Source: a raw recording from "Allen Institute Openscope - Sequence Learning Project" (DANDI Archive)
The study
Head-fixed mice on a running wheel passively watch three 2 s natural movie clips (A, B, C) while two-photon imaging covers four visual cortical areas at two depths each. The project asks whether cortical neurons come to predict a trained sequence, and whether this is common to several areas.

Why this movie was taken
It is one excerpt of many recordings, not chosen for what it shows. Awake male mouse 684475 (107 days old, Cux2-CreERT2;Camk2a-tTA;Ai93) has GCaMP6f in upper-layer excitatory neurons, brighter when a cell fires. Area LM, 170 µm deep, in a training session with two earlier ones on record; A-B-C repeats 424-434 of 500, 42 min in. Left: fluorescence, fixed contrast. Right: dF/F against each pixel's median in this clip, black 0% to white +40%; flickering speckle is noise. 142 frames over 59.26 s, about 0.42 s apart, each averaging 4 raw frames; 1.21 µm per pixel. Clips run back to back: A starts at 0.8 s, B at 2.8 s, C at 4.8 s, then every 6 s. Recorded running speed is 0 throughout. Motion-corrected by the authors, cropped, shrunk and smoothed; brief events are blurred, and steady activity is hidden on the right.

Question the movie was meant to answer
Which parts of the field change in brightness, when, and does any change relate to clip A, B or C or recur across repeats?

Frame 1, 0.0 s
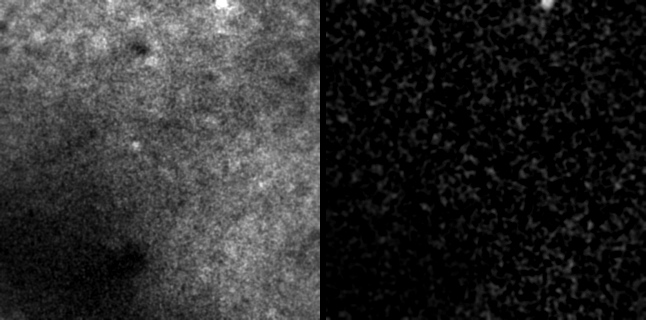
This is layer 2/3 of area LM, a higher visual area that receives input from V1 and other visual areas. Excitatory pyramidal neurons here carry GCaMP6f: spikes open voltage-gated calcium channels, calcium binds the sensor, and a cell brightens quickly, then fades over some hundreds of milliseconds as calcium is cleared. Between the cell bodies, the hazy glow is probably neuropil, the mesh of labelled dendrites and axons. The broad dim region is probably shadowed by a blood vessel above it, and the small dark spots may be vessels in cross-section or unlabelled cell bodies, so silence in the dim area is weak evidence of inactivity.

The experiment asks whether these neurons respond to particular moments of clips A, B and C, and whether such responses recur or come to anticipate the trained order. Upper-layer neurons elsewhere in mouse visual cortex fire sparsely, so few cells may be active at once.

The previous clip C is in its last 0.8 s. One compact, cell-sized source at the field's edge is well above its own median, so a neuron there has probably just been firing. A smaller bright spot near the centre shows no such rise, so its brightness is steady baseline. The rest, including the close-up, shows only noise-like speckle. One event cannot yet be tied to C.

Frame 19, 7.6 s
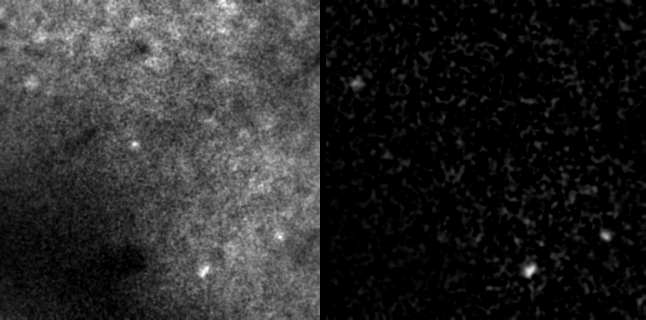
Layer 2/3 neurons fire sparsely and in turn, and clip A already recruits several together. The edge neuron's calcium signal has faded by 0.4 s. At 1.7 s, 0.9 s into A, a right-half neuron with a thin process lit beside it and a cell near the upper-left edge reach the display limit, with a weaker source beside the dark spot. By 2.1 s the upper-left cell has faded, the right-half neuron persists, and a strong top-edge cell has joined.

B brings mostly single cells, the strongest near the top at 4.2 s. In C, the small central source rises at 5.9 s and is joined by a rounder one in the shadowed region at 6.3 s, 1.5 s into C. The central source therefore has a bright baseline but also responds, and the shadow does not hide every active cell.

Early in the next A (7.1 s) two lower-field neurons fire together. By 7.6 s one has gone, the other is fading, and the upper-left cell is weakly up, 0.8 s into A. That is its first match in phase, though chance remains possible.

The faint, widespread rise at 1.3 s may be neuropil or slight axial movement.

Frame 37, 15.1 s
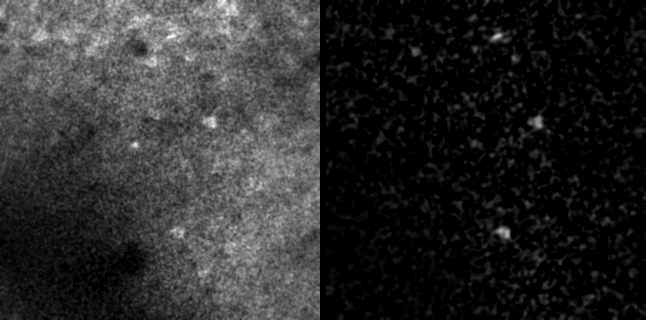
Activity stays sparse, and two neurons now recur in mid-A. The right-half neuron is at the display limit at 8.0 s, 1.2 s into A, and again at 13.9 s, 1.1 s into the next, each time with a thin process lit beside it, probably a dendrite filled with calcium during a spike burst. With its event at 1.7 s, that is three As in three. The cell near the upper-left edge, weakly up at 7.6 s, returns at 13.4-13.9 s, also its third A in a row. Repeated timing across three cycles makes a response to A likelier than chance. A source beside the dark spot and a top-edge cell join them at 13.9 s.

The stronger lower cell from 7.1 s is up again at 13.0 s, 0.2 s into A, without its neighbour.

At 10.1 s, 1.3 s into B, a right-half cell is strongest among several weaker sources. Another fires near the shadow's margin late in C (12.6 s), well away from the round cell of 6.3 s. By 15.1 s the strong A neuron is silent and other sources are up, 0.3 s into B; calcium lag means they could reflect late A.

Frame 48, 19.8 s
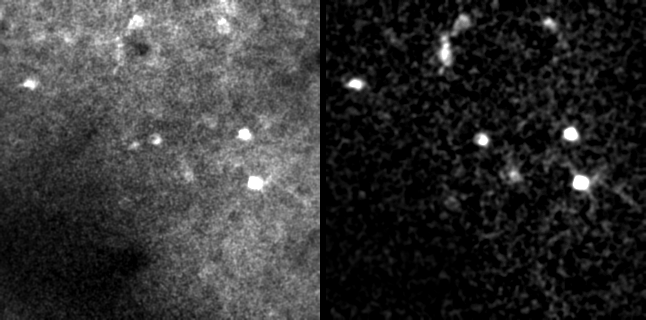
A group of layer 2/3 neurons fires almost together in the middle of clip A, the most concentrated activity so far. Almost no cells stand out 0.1 s into A (18.9 s), but by 19.8 s, 1.0 s into A, at least six sources are up, several at the +40% limit. The strongest, in the right half, has now fired at about this phase of all four As shown, and so has the cell near the upper-left edge, which strengthens the case for a response to A. The rest of the group is more variable. Shared visual drive is the likeliest cause, though a brief change in arousal could add cells.

Beside the dark spot, a streak about 40 µm long lights up where a weaker source rose in the three earlier As. It could be a calcium-filled dendrite with its cell body, or neighbouring cells. The steady central spot barely changes while its rounder neighbour fires.

Earlier, one source from 15.1 s is still brighter at 15.6 s, and all fade by 16.0 s, when a cell left of the dark spot is up, 1.2 s into B. In C, a cell near the upper-left corner is up at 18.1 s, and a different top-edge neuron at 18.5 s (1.7 s into C).

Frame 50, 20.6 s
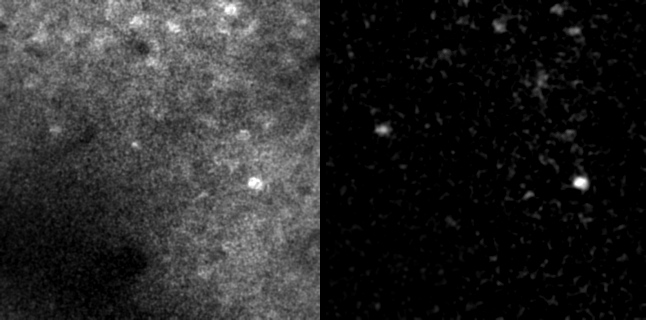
The burst of firing in mid-A breaks up within 0.8 s, still inside clip A, so most of these neurons probably fired only briefly. By 20.2 s, 1.4 s into A, the neuron near the upper-left edge has lost its signal and the round one near the centre has nearly done so, at about the speed expected for GCaMP6f after a few spikes. The upper cell of the right-hand pair is shrinking then and close to baseline at 20.6 s. The strongest neuron is still at the display limit at 20.2 s and remains clearly up at 20.6 s. It may have fired more or for longer, or simply started from a higher peak hidden by the limit.

A different cell beside the shadow is up at 20.6 s but not at 20.2 s, so firing may be passing to other neurons late in A; the next repeats can test that. The widespread background signal also drops at 20.6 s without a detectable change of focus, consistent with quieter neuropil.

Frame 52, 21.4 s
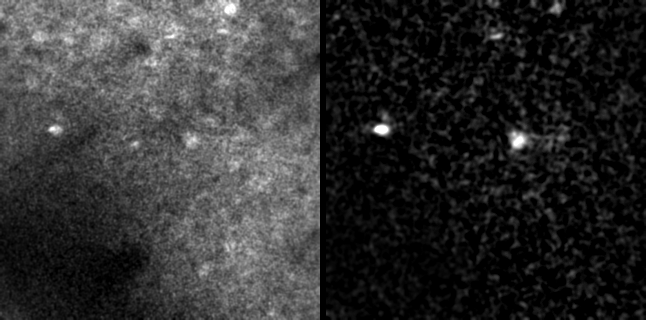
Firing passes from the mid-A group to a few other layer 2/3 neurons as A gives way to B at 20.8 s. The strongest A cell fades sharply by 21.0 s and is lost in the noise by 21.4 s, as expected if its spiking has stopped and calcium is being cleared. The cell beside the shadow does the opposite: already rising at 20.6 s, it reaches the display limit by 21.0 s and stays there at 21.4 s, 0.6 s into B. Its rise may have begun before B could drive it, although each frame averages about 0.4 s and could stretch past B's start. Late A or the very start of B could drive it; anticipation of B is possible but untested.

A neuron right of the central spot appears only at 21.4 s, a better candidate for a response to B. A top-edge cell peaks at 21.0 s. It is the one that fired late in C at 18.5 s and in mid-A at 2.1 and 13.9 s, so it is not exclusive to one clip.

The widespread dip at 20.6 s reversed within one frame, so it is weak evidence for quieter neuropil.

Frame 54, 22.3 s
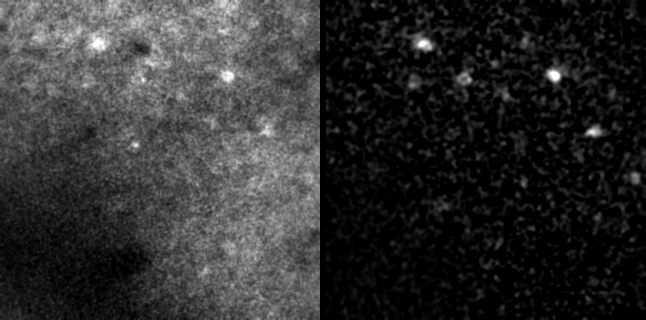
A new set of layer 2/3 neurons becomes active in the second half of clip B as the earlier pair falls silent. The cell beside the shadow and the one right of the central spot both dim by 21.9 s and are lost in the noise by 22.3 s, so their spiking has probably stopped. The cell left of the dark spot starts faintly at 21.9 s and is strong at 22.3 s, 1.5 s into B. Two cells in the right half join it only at 22.3 s, with several weaker ones.

One weaker source, below the dark spot, is a ring, as expected of a cell body whose nucleus excludes GCaMP6f, which supports somatic firing there.

C has not yet started, so it cannot be driving these cells. A moment in B is the simplest cause. The cell left of the dark spot and the right-half pair were also up 1.3 s into B at 10.1 s, more weakly, and the first of them again at 16.0 s. That recurrence favours B tuning with variable strength over spontaneous firing, although anticipation of C remains possible.

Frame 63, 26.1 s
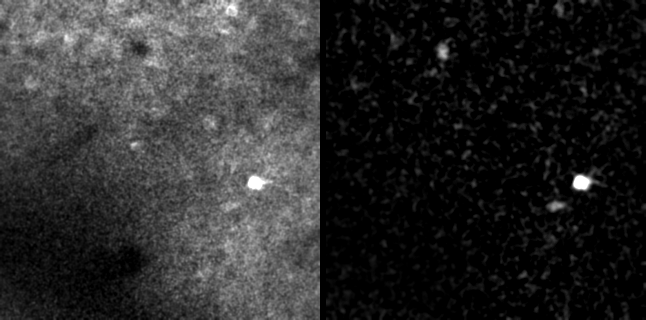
The layer 2/3 population goes quiet through early clip C, and then a strong A-linked neuron fires again in the next repeat. At 26.1 s, 1.3 s into A, the right-half cell reaches the display limit with a thin process lit beside it. It has now responded in all five As shown, so chance is unlikely. The upper-left edge cell fires just before it, strong at 25.6 s (0.8 s into A) and gone by 26.1 s, as it has done in every A. Two weaker sources accompany the strong cell, one beside the dark spot where the streak was seen. The upper right-hand cell and the round central one from 19.8 s stay silent throughout this A, so they respond less reliably.

Earlier, the late-B activity moves on: by 22.7 s the two strongest cells are lost in the noise, while the ring-shaped cell and its neighbour brighten. Both are silent by 23.5 s, 0.7 s into C. A top-edge cell and the round one in the shadow are up at 24.4 s, 1.6 s into C. Both were up at nearly this phase at 18.5 s, the round one weakly, so late-C firing recurs, but the top-edge cell also fires in A.

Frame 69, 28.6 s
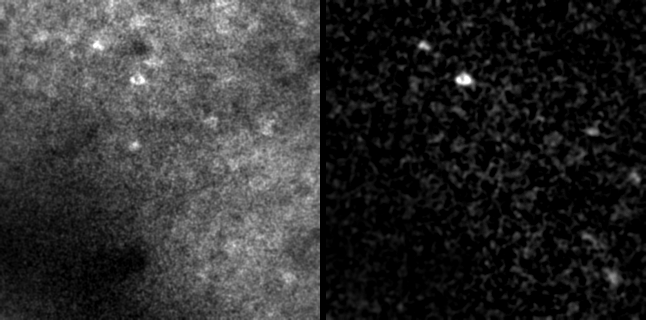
The layer 2/3 population now repeats not just single responses but an order of firing, good evidence that the clips drive it. The strong A cell has almost lost its signal by 26.5 s. A cell beside the shadow rises faintly then, 1.7 s into A, and stays up until 0.5 s into B. A cell right of the central spot joins at 27.3 s, one left of the dark spot reaches the limit at 28.2 s, 1.4 s into B, and a ring-shaped cell below the dark spot follows at 28.6 s. Judging by position, these are the four cells that fired at nearly the same phases one repeat earlier, which supports B tuning of the last two.

Probably each neuron responds to a different image feature as it passes. The fixed order cannot separate this from sequence prediction.

Variability remains: a cell near the top, just above the dark spot, fires strongly at 26.5 s, 1.7 s into A, where in the previous A it was weaker and earlier (19.8-20.2 s).

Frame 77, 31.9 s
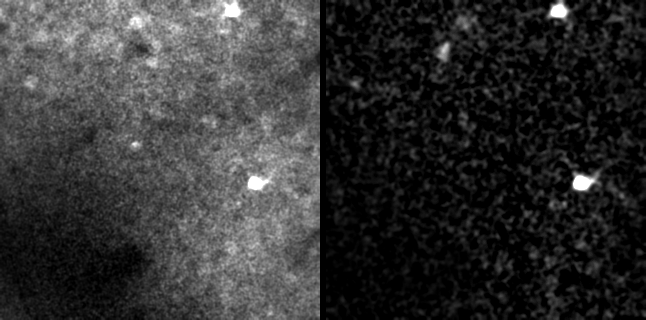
Mid-clip A again drives the strong right-hand neuron, its sixth A in a row. It is silent 0.7 s into A (31.5 s) and at the display limit by 1.1 s (31.9 s), with its thin process lit again. The upper-left edge cell fires earlier, at 31.5 s, and is fading as the strong cell rises, the same order as one repeat before. A top-edge cell also reaches the limit at 31.9 s; it lies well to one side of the cell of 26.5 s and is the neuron that fired in mid-A at 2.1 and 13.9 s.

Late C also recurs. After the late-B cells fall silent by 29.0 s, the small central neuron fires strongly 1.0 s into C, and is fading at 1.5 s (30.3 s) when the round cell in the shadow joins it. The same pair was up at this phase at 5.9-6.3 s. Both are nearly back to baseline by 30.7 s. The round cell has also fired late in most of the intervening Cs, but the central neuron stayed silent in all three, so its response is unreliable.

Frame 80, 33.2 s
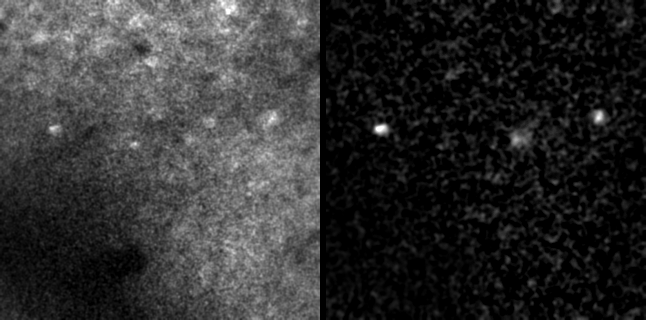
The layer 2/3 population hands over from mid-A to early-B firing again, but with altered timing. The strong A neuron is still clearly up at 32.4 s and lost in the noise by 32.8 s, consistent with a brief burst followed by calcium clearance. The top-edge cell remains strong 1.6 s into A, then collapses by 32.8 s. The separate cell above the dark spot, strong at 26.5 s, is moderately up at 32.4 s, so its late-A firing recurs.

At 33.2 s, 0.4 s into B, a broad, weak source appears right of the central spot, at the position seen early in the previous two Bs. Three matches strengthen the case for a response to B, although its diffuse outline suggests an out-of-focus cell or local neuropil.

The cell beside the shadow appears only at 33.2 s, as a compact source at its earlier position. Its late-A onset was not reproduced, which weakens any claim of reliable anticipation. Another cell, farther right, is already up by 32.8 s, too early for B to be its likely driver.

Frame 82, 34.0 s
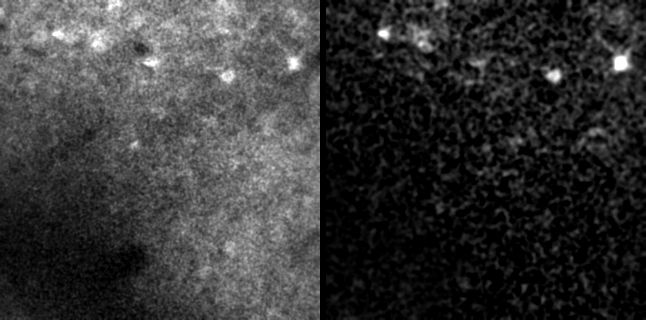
The layer 2/3 population moves from a few early-B cells to a mid-B group in under a second. The shadow-side cell and the one farther right are lost in the noise by 33.6 s, so each probably fired only briefly. The source right of the central spot instead sharpens and strengthens at 33.6 s, 0.8 s into B, then nearly vanishes by 34.0 s. That compact, cell-sized peak makes a neuron's cell body likelier than the diffuse neuropil I suggested, and supports its early-B response.

At 34.0 s, 1.2 s into B, several neurons near the top rise within one frame. The strongest, at the right edge, exceeds the display limit with two thin processes, probably dendrites filled with calcium during a burst; it has not fired before in this excerpt. Its neighbour to the left has, at 10.1 and 22.3 s, 1.3-1.5 s into B. The weaker, diffuse source left of the dark spot is the late-B cell, now up in five Bs in a row. So a recurring mid-to-late-B set is joined by a cell that responds rarely.

The background also rises, so shared input to the neuropil may contribute to the weakest signals.

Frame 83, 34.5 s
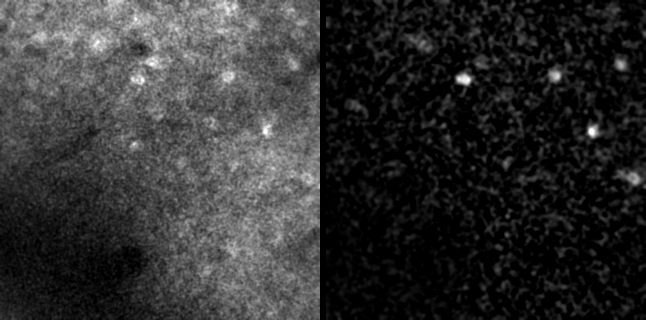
The layer 2/3 population shifts from its mid-B group to late-B cells within one frame. The right-edge neuron falls from beyond the display limit to a moderate signal and its two processes vanish, as expected if a burst ended and calcium is being cleared. Its neighbour to the left dims only slightly, so it probably kept firing a little longer. The upper-left cell is already lost in the noise.

Three neurons that were at most faint at 34.0 s become strong. The brightest pair is the ring-shaped cell just below the dark spot and a compact cell in the right half; a third, ring-shaped, lies near the right edge. All three were up at nearly this phase of the last two Bs (22.3-22.7 and 28.6 s), now 1.7 s into B, which supports late-B tuning. C starts 0.3 s later, so it cannot be driving them, though anticipation remains untested.

The diffuse source left of the dark spot has weakened without the strong peak seen at 28.2 s, so its response varies in strength.

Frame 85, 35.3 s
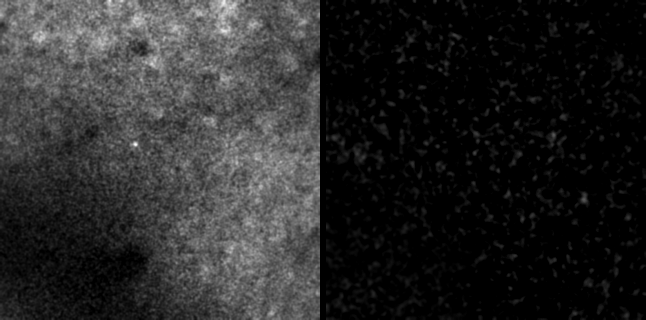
The layer 2/3 population falls quiet as B gives way to C, as it has near the start of every earlier C in this excerpt. By 34.9 s, 0.1 s into C, most late-B cells are lost in the noise; the ring-shaped cell below the dark spot and the one near the right edge keep only weak signals, gone by 35.3 s. The drop comes too early for C to have suppressed them; more likely their drive in B had already ended and calcium was being cleared. This supports brief firing tied to late B, with none of these cells carrying activity on through early C.

At 35.3 s, 0.5 s into C, the neuropil background also dims across the field. The fine structure of the tissue stays in register and in focus, so axial movement is not needed to explain the dip; quieter neuropil is possible, but a field-wide change in signal from another cause cannot be excluded.

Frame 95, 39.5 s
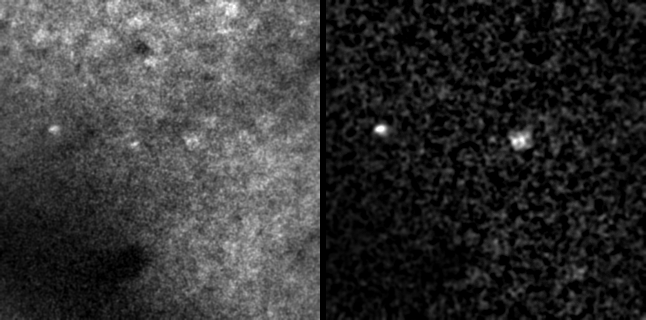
The layer 2/3 population runs through late C, mid-A and early B in much the same order as before. Near the top, one cell is up 0.9-1.3 s into C (35.7-36.1 s), followed at 1.8 s by a different neighbour. The second is the top-edge neuron that has fired late in several Cs, and it is up again 1.4 s into A (38.2 s), so it keeps responding in both clips.

The strong right-hand neuron is at the display limit at 37.8 s and still strong at 38.2 s, with an elongated source beside it, its seventh A in a row; the upper-left edge cell is up with it at 37.8 s. The strong neuron and the elongated source are lost in the noise by 38.7 s.

The cell beside the shadow rises faintly at 38.7 s and is strong from 39.1 s, 0.3 s into B. That partly restores its early onset, but averaging may stretch the 38.7 s frame past B's start, so anticipation is not shown. The source right of the central spot, again broad, is up at 39.5 s, its fourth clear early-B response in a row. The background also rises then, perhaps from shared input to the neuropil.

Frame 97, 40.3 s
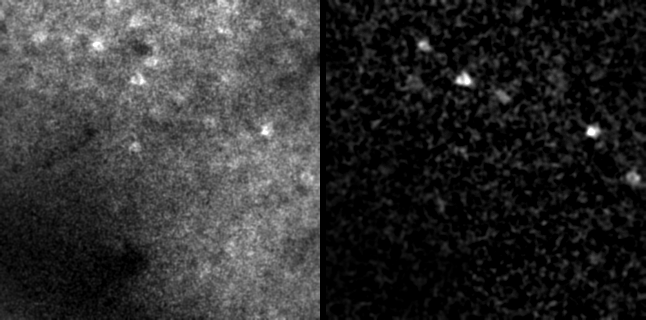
Late clip B again recruits a recognisable set of layer 2/3 neurons, a close repeat of the late-B group. Both early-B cells, beside the shadow and right of the central spot, are essentially lost in the noise by 39.9 s, so their firing was probably brief. The cell left of the dark spot begins faintly then, 1.1 s into B, and is stronger at 40.3 s (1.5 s). Three others appear clearly only at 40.3 s: the cell just below the dark spot, the compact right-half cell and the one near the right edge. They occupy the positions of the three from 34.5 s, 1.7 s into the previous B, and of the weaker late-B events before it, so this is the fourth B in a row with the set.

A shared moment in B probably drives them, perhaps through different image features. C is still 0.5 s away, but their consistent timing cannot exclude anticipation. Some strengths vary: the right-half cell that joined at 22.3 and 34.0 s stays nearly silent.

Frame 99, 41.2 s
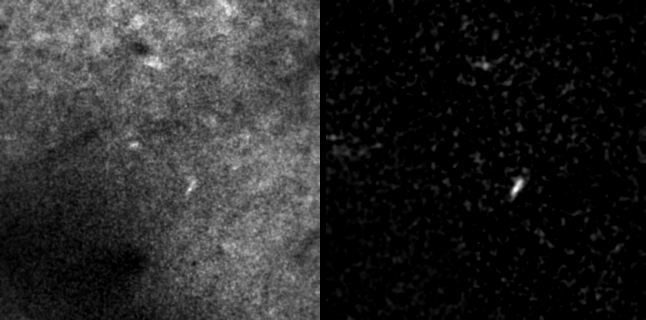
The layer 2/3 population drops out of late-B firing into early C once more, but this time one new source lights up. The late-B cells fade at different rates: by 40.8 s, as C begins, the cell left of the dark spot is lost in the noise and the right-hand pair is faint. The cell just below the dark spot is still strong and ring-shaped, so it probably fired longer or later. By 41.2 s it too is lost.

The new source, near the shadow's margin, rises within one frame, 0.4 s into C. Its narrow, slanted shape, about 23 µm long and 8 µm wide, suggests a stretch of dendrite filling with calcium, though a tilted or partly out-of-focus cell body is possible. It has no match at this phase of earlier repeats.

The neuropil dims now, as at 35.3 s (0.5 s into C), but neither dip comes with a detectable shift of the tissue. Movement is therefore an unlikely source of the new structure, which was absent at 35.3 s.

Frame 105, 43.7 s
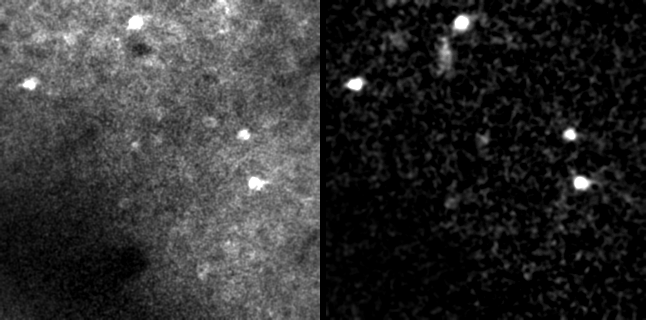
Mid-clip A recruits a strongly coactive layer 2/3 group again. At 43.7 s, 0.9 s into A, four neurons reach the display limit within one frame: one above the dark spot with a streak beside it, one at the upper left and the right-hand pair. All hold the positions of members of the 19.8 s group, so shared visual drive looks likelier than a chance arousal change. The lower right-hand and upper-left cells have now responded in all eight As shown. The upper right-hand cell, by contrast, was silent or weak in the three As since 19.8 s, so the large group is a reliable core joined by cells that respond only on some repeats.

Late C also recurs: the top-edge cell and the round one in the shadow are up 1.6 s into C (42.4 s), as at 24.4 s, and faded by 42.9 s. A third lies just right of the steady central spot, the round cell of the 19.8 s group, so it is not specific to A; the central spot itself stays flat.

The slanted source has nearly faded by 41.6 s while the background is still dim, which favours a brief calcium event over movement.

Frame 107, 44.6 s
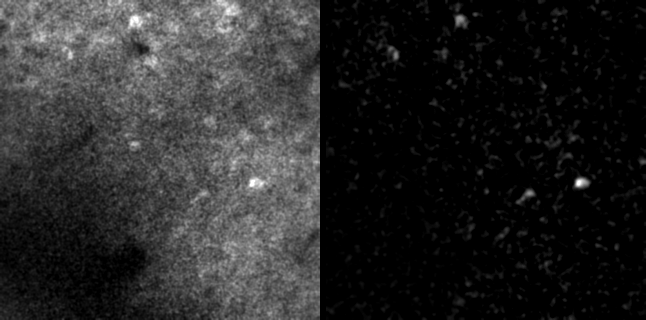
The coactive mid-A group breaks up, with each layer 2/3 neuron following its own time course. By 44.1 s, 1.3 s into A, the upper-left cell and the upper right-hand cell have lost most of their signal, so their spiking was probably brief. The lower right-hand neuron stays at the display limit and is still clearly up at 44.6 s, as at 20.6 s, so its firing probably lasts longer.

The streak beside the dark spot shrinks from about 43 µm long to a compact, strong source of about 20 by 15 µm at 44.1 s, then almost vanishes. It is therefore likelier to include a cell body than to be dendrite alone. It lies some 25 µm from the late-B cell left of the dark spot, so they are separate, and it has been lit in mid-A in every repeat so far.

At 44.6 s, 1.8 s into A, a weak slanted source rises near the shadow's margin. It lies about 16 µm from the structure of 41.2 s and at a different angle, so it is probably another process or cell. The shadow-side cell itself stays silent. The background dims at 44.6 s with no detectable loss of focus.

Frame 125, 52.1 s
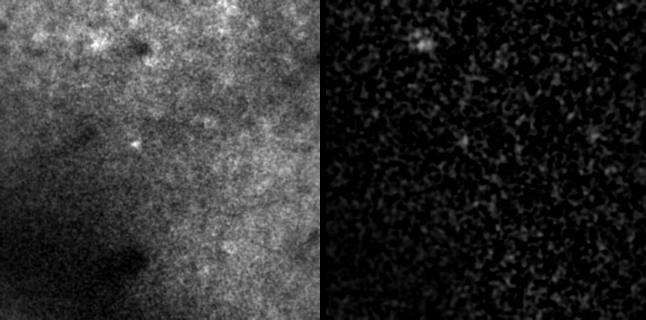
Several layer 2/3 neurons fire again at their usual phases across one full A-B-C cycle, which favours drive by specific clip moments over spontaneous firing. At 45.4-45.8 s only a weak source right of the central spot stands out clearly, its fifth clear early-B response in a row, while the cell beside the shadow skips this B. Late B returns at 46.2 s, 1.4 s into B, when the cell left of the dark spot is near the display limit and the compact right-half cell is moderately up; the cell below the dark spot stays silent. Early C is quiet again. At 48.3 s, 1.5 s into C, the round cell in the shadow is strongly up, as in most Cs so far, so it is the best candidate for late-C tuning.

The upper-left edge cell is strong at 49.6 s, 0.8 s into A. The right-hand A neuron follows at 50.0 s, 1.2 s in, at the display limit, its ninth A in a row, with the source beside the dark spot. The shadow-side cell rises only weakly at the start of B. At 52.1 s, 1.3 s into B, the cell left of the dark spot rises, diffuse and moderate, near its usual phase.

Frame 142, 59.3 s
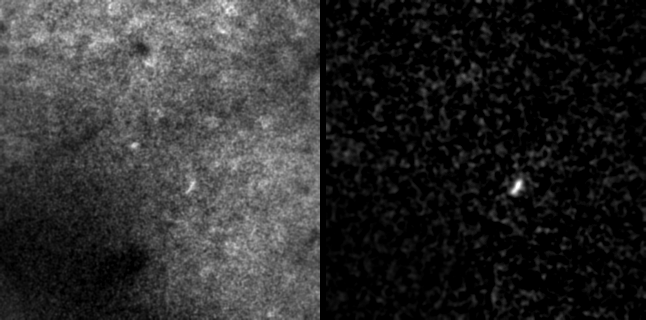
Clip-locked responses run through one more cycle, then an early-C event recurs as the movie ends. At 54.2-54.6 s, late in C, the round cell in the shadow fires and the top-edge neuron joins it; both are lost by 55.5 s. The upper-left edge cell is rising then, 0.7 s into A, its tenth A in ten. The strong right-hand neuron also responds, but more weakly than in any earlier A (55.9-56.3 s), while its upper neighbour reaches the limit at 56.3 s. The shadow-side cell is up at 56.7 s, as B is about to begin, and stays up to 57.6 s, joined by the source right of the central spot. Late B is strong: at 58.4 s, 1.6 s into B, the ring-shaped cell below the dark spot, the compact right-half cell and the right-edge cell return together, while the cell left of the dark spot does not.

At 59.3 s, 0.5 s into C, a narrow, slanted source is strongly up, at the place and nearly the phase of 41.2 s. Its shape still suggests dendrite.

Overall, several sparse responses recur at fixed clip phases with variable strength. Visual drive is the simplest cause; this fixed order cannot test prediction.

